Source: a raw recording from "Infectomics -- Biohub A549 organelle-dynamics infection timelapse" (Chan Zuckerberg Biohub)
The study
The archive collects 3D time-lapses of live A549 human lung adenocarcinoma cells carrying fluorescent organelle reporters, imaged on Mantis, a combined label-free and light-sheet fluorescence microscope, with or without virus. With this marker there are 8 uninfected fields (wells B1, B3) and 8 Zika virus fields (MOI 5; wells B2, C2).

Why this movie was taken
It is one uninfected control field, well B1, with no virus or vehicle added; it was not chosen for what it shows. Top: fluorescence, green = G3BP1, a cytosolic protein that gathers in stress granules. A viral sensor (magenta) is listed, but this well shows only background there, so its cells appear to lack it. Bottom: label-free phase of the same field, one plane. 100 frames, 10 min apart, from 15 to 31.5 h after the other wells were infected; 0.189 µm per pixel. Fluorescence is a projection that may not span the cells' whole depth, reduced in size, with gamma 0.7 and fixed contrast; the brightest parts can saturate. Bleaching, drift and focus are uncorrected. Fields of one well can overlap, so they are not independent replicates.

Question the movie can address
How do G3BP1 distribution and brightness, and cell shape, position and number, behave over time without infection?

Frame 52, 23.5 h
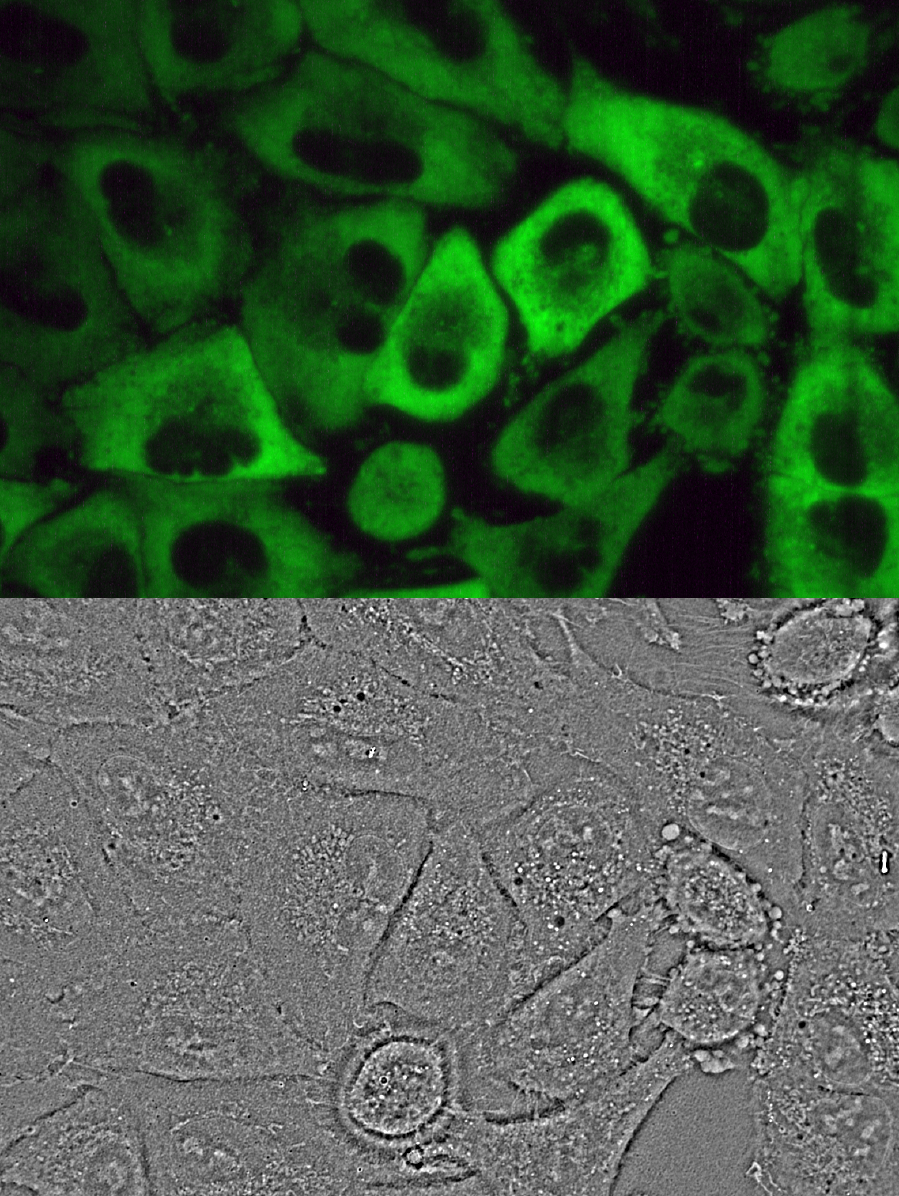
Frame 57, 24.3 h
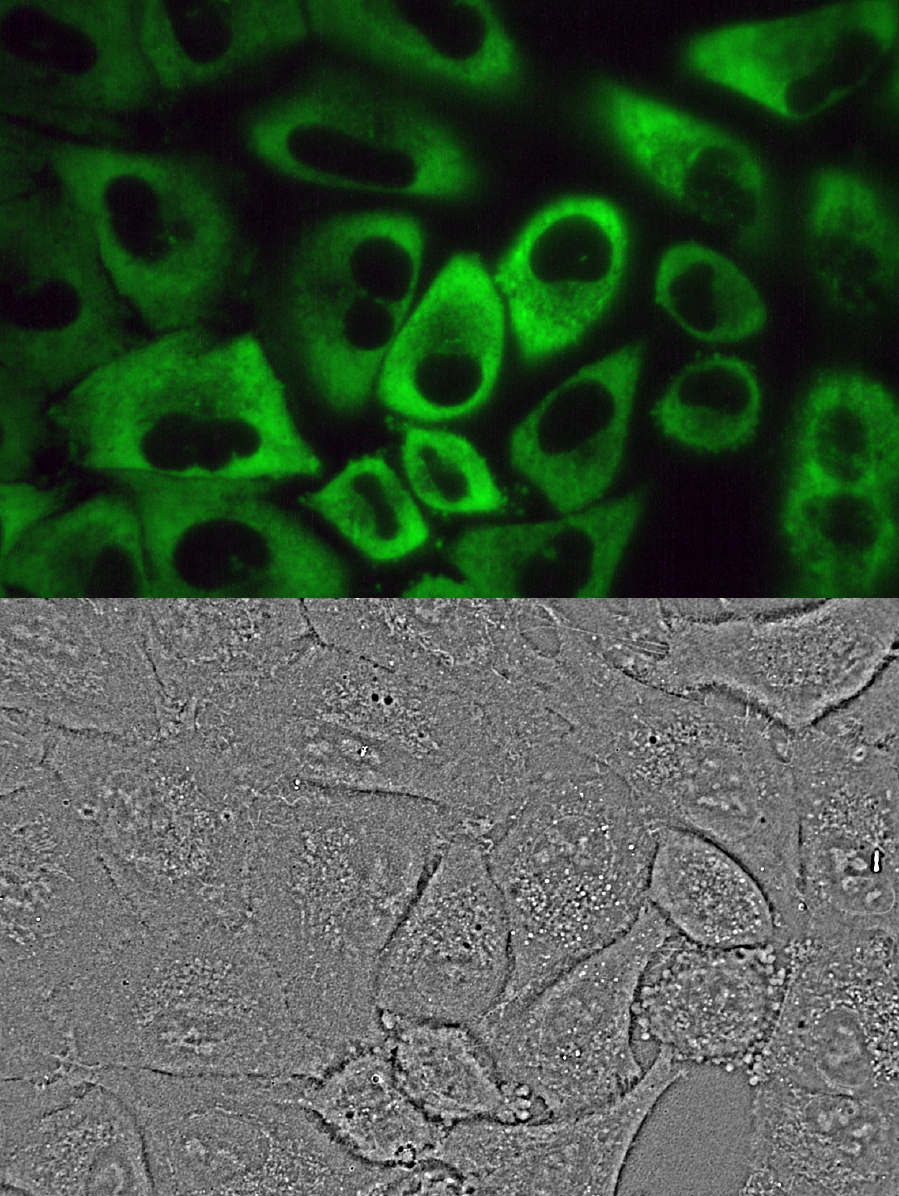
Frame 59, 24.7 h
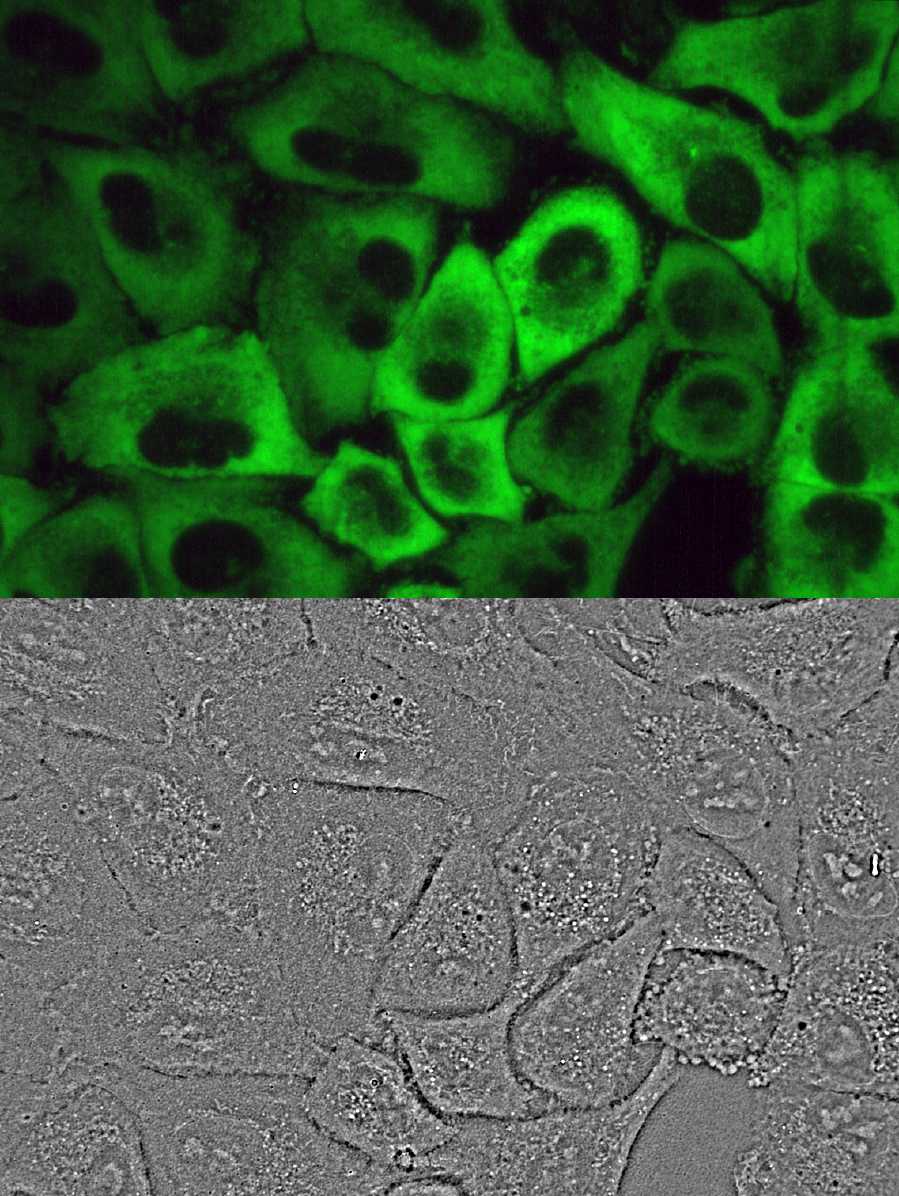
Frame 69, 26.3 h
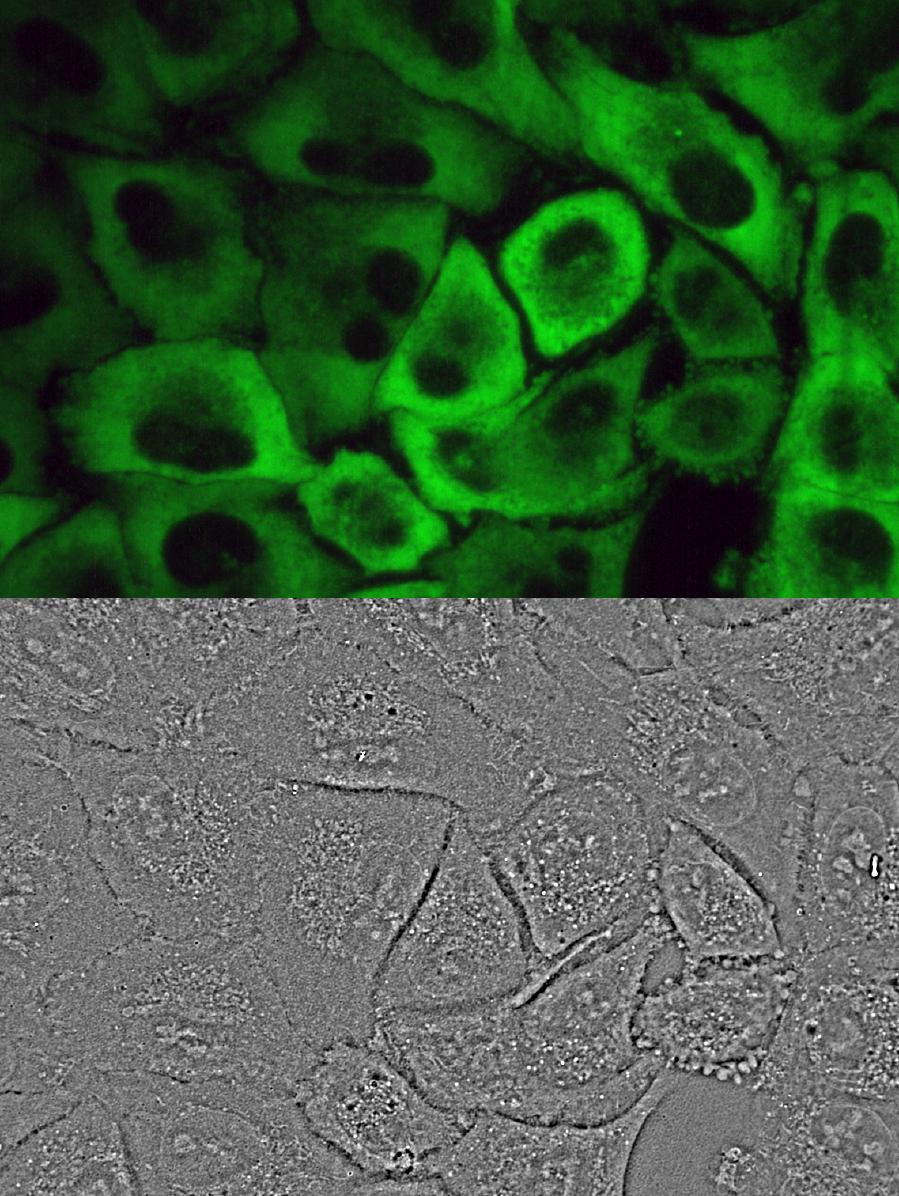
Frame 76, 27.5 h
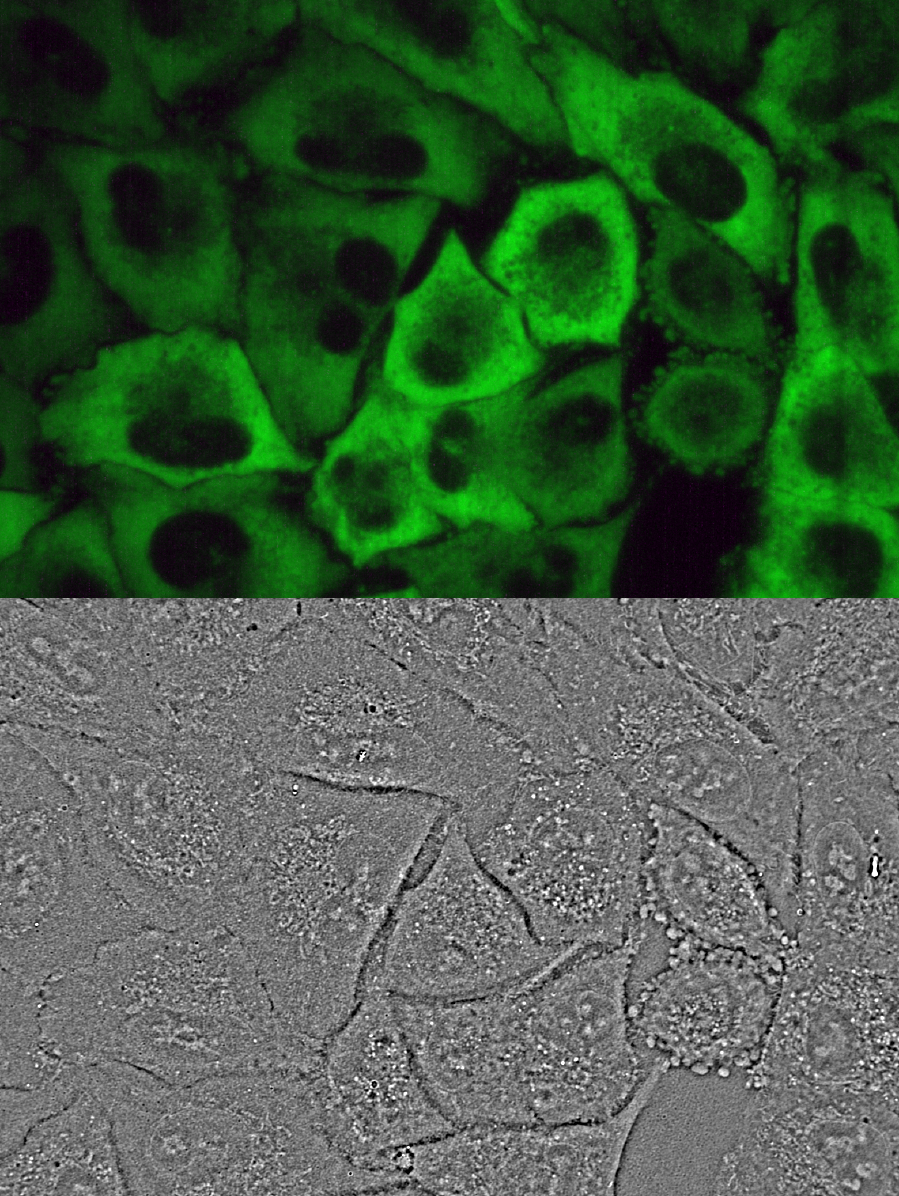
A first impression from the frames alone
Both sisters stay bleb-fringed for more than 8 h after cleavage. Seen: the round neighbour cleaves at about 22.8-23.0 h. Both daughters still carry G3BP1-positive beads or blebs around their margins at 31.5 h, and they spread far less than daughters of the other divisions. G3BP1-poor nuclei persist without fragmentation. Established: blebbing in late cytokinesis normally ends as cells re-adhere. Inference: because both sisters share the state, the cause may be inherited (high cortical contractility, weak adhesion, a segregation error). Shared crowding and a slow sublethal state are alternatives. The notes report a partly similar daughter in another field of the well, so it is not unique.

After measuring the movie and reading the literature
Two sister cells kept blebbing after division
After one uninfected lung cancer cell divided, both daughters kept making small round bulges around their edges until filming stopped about 8.5 hours later; single daughters of two other divisions did so for hours as well, so this looks like ordinary variation in blebbing, and its cause and inheritance are untested.

The cause of this behaviour cannot be tested here: there is no adhesion, myosin, vimentin or caspase reporter, no z-stack, and frames are 10 min apart. What can be shown is the behaviour itself, in one pair of sisters.

A smooth-edged A549 cell in an uninfected field rounds up and divides by 23.0 h. Its daughters emerge with the usual violent blebbing of late cytokinesis, and G3BP1-filled beads then ring both margins in most frames viewed until filming ends at 31.5 h. Large phase beads number 0.7-2.3 per 10 um of edge, against about 0.3-0.8 in four smooth daughters of two other divisions. The separation is not clean: the upper sister falls to 0.71 at 1-2 h, and a smooth-looking daughter elsewhere reaches 1.19.

The beads are not debris. They are spherical, filled with cytosol, and differently arranged in every 10-min frame, and the edge pattern shows almost no persistence (0.19 at lag 1, 0.16 at lag 24, against 0.32 at lag 1 on a smooth daughter). They appear in the single-plane phase image as well as the projection, so projection did not make them. Nuclei stay whole and the cells do not shrink, which argues against apoptosis in this period. 'Spread far less' is too strong: about 410-460 um2 against about 490-550 in the few traceable daughters. The nuclei also become less dark, perhaps because the cells stay tall; this is untested.

Among 17 daughters of nine divisions viewed long enough to classify, chosen by eye, four bleb for hours: this pair and one daughter in each of two other fields of the same well, which may overlap. In one of those two divisions the sister is smooth, so sisters share the state in one of two informative divisions, and inheritance is not established. That daughter's blebbing is intermittent and its count is often no higher than in controls. The other daughter loses its obvious fringe by the end. The neighbour beside our sisters carried bead clusters before their mother divided, so beads are not confined to this family; yet the next division in the same field became smooth within about two hours. In B3 a phase-plane shift made many margins look beaded, a warning about focus.

The best account is known non-apoptotic blebbing, prolonged after division. The nearest paper opened links blebbing at cytokinesis to edges lacking vimentin and reports heterogeneity among cells (PMC10778383); in stem cells FAK inhibition prolongs it (PMC6414319). Only the duration in a few untreated daughters may be unreported; the searches were shallow, and the record is silent.

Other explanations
1. State inherited from the mother. FOR: both sisters share it from birth. AGAINST: 1 pair only; the sisters share one crowded pocket; in the other division with both sisters followed, only one blebs; the mother was smooth just before division. About 10%.
2. Local setting (crowding, poor footing, gap). FOR: sisters touch each other and the gap; the right-hand neighbour carried bead clusters there at frames 18-44, before this division. AGAINST: the next division in the same field became smooth within about 2 h. About 40%, compatible with the main explanation.
3. Slow sublethal damage, including phototoxicity. FOR: reduced spreading, higher nuclear signal. AGAINST: no fragmentation; fringe lost in another daughter. About 15%.
4. Static debris, migrasomes or retraction remnants. AGAINST: pattern changes every frame. Below 5%.
5. Focus effect. Phase-plane shift changes bead visibility in B3_001001. In the main movie beads appear in both channels while other daughters in the same frames are smooth. Below 5% as whole cause.
6. Segregation error: no visible micronucleus, no DNA marker; cannot tell.

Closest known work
Nearest: PMC10778383 (passages read), vimentin distribution controls blebbing, HT1080. Same: blebbing of both daughters at early cytokinesis as they re-spread; heterogeneity between cells and edges. Differs: interphase blebbing was induced with CK-666; no 8-h untreated daughters in the passages read. What is left as new is only the duration in a few untreated A549 daughters.
PMC6414319 (passages read), dynamic blebbing in hESC: tied to failed attachment, stopped by laminin, prolonged by FAK inhibition. Differs: freshly plated stem cells.
PMC7614879 (passages read): Ras makes sisters respread asymmetrically. Relevant to the unlike M3 sisters (A549 is KRAS-mutant, established knowledge). Differs: MCF10A; no persistent blebbing in the passages read.
PMC4328143 (abstract only): contractility-driven stable-bleb motility in zebrafish; different form, no division.

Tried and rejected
Small-scale LoG count: poor discrimination because granules are counted; replaced by larger beads at three thresholds, still overlapping for some daughters. M3low's large-bead count at 2-8.6 h (0.36-0.55) is no higher than smooth controls, so its 15 h is intermittent and rests on viewing. The B1_000000 lower-right daughter was judged by eye only. O3fr looked fringed early, scored 0.57-1.03, and was not counted as a repeat. Whole-field bead heat maps saturated, unused. Automated mitosis detection mostly noise, unused. Edge tracing failed in crowded cells; area-jump frames removed, leaving few frames for C, D, P2R. No full census, so no frequency.

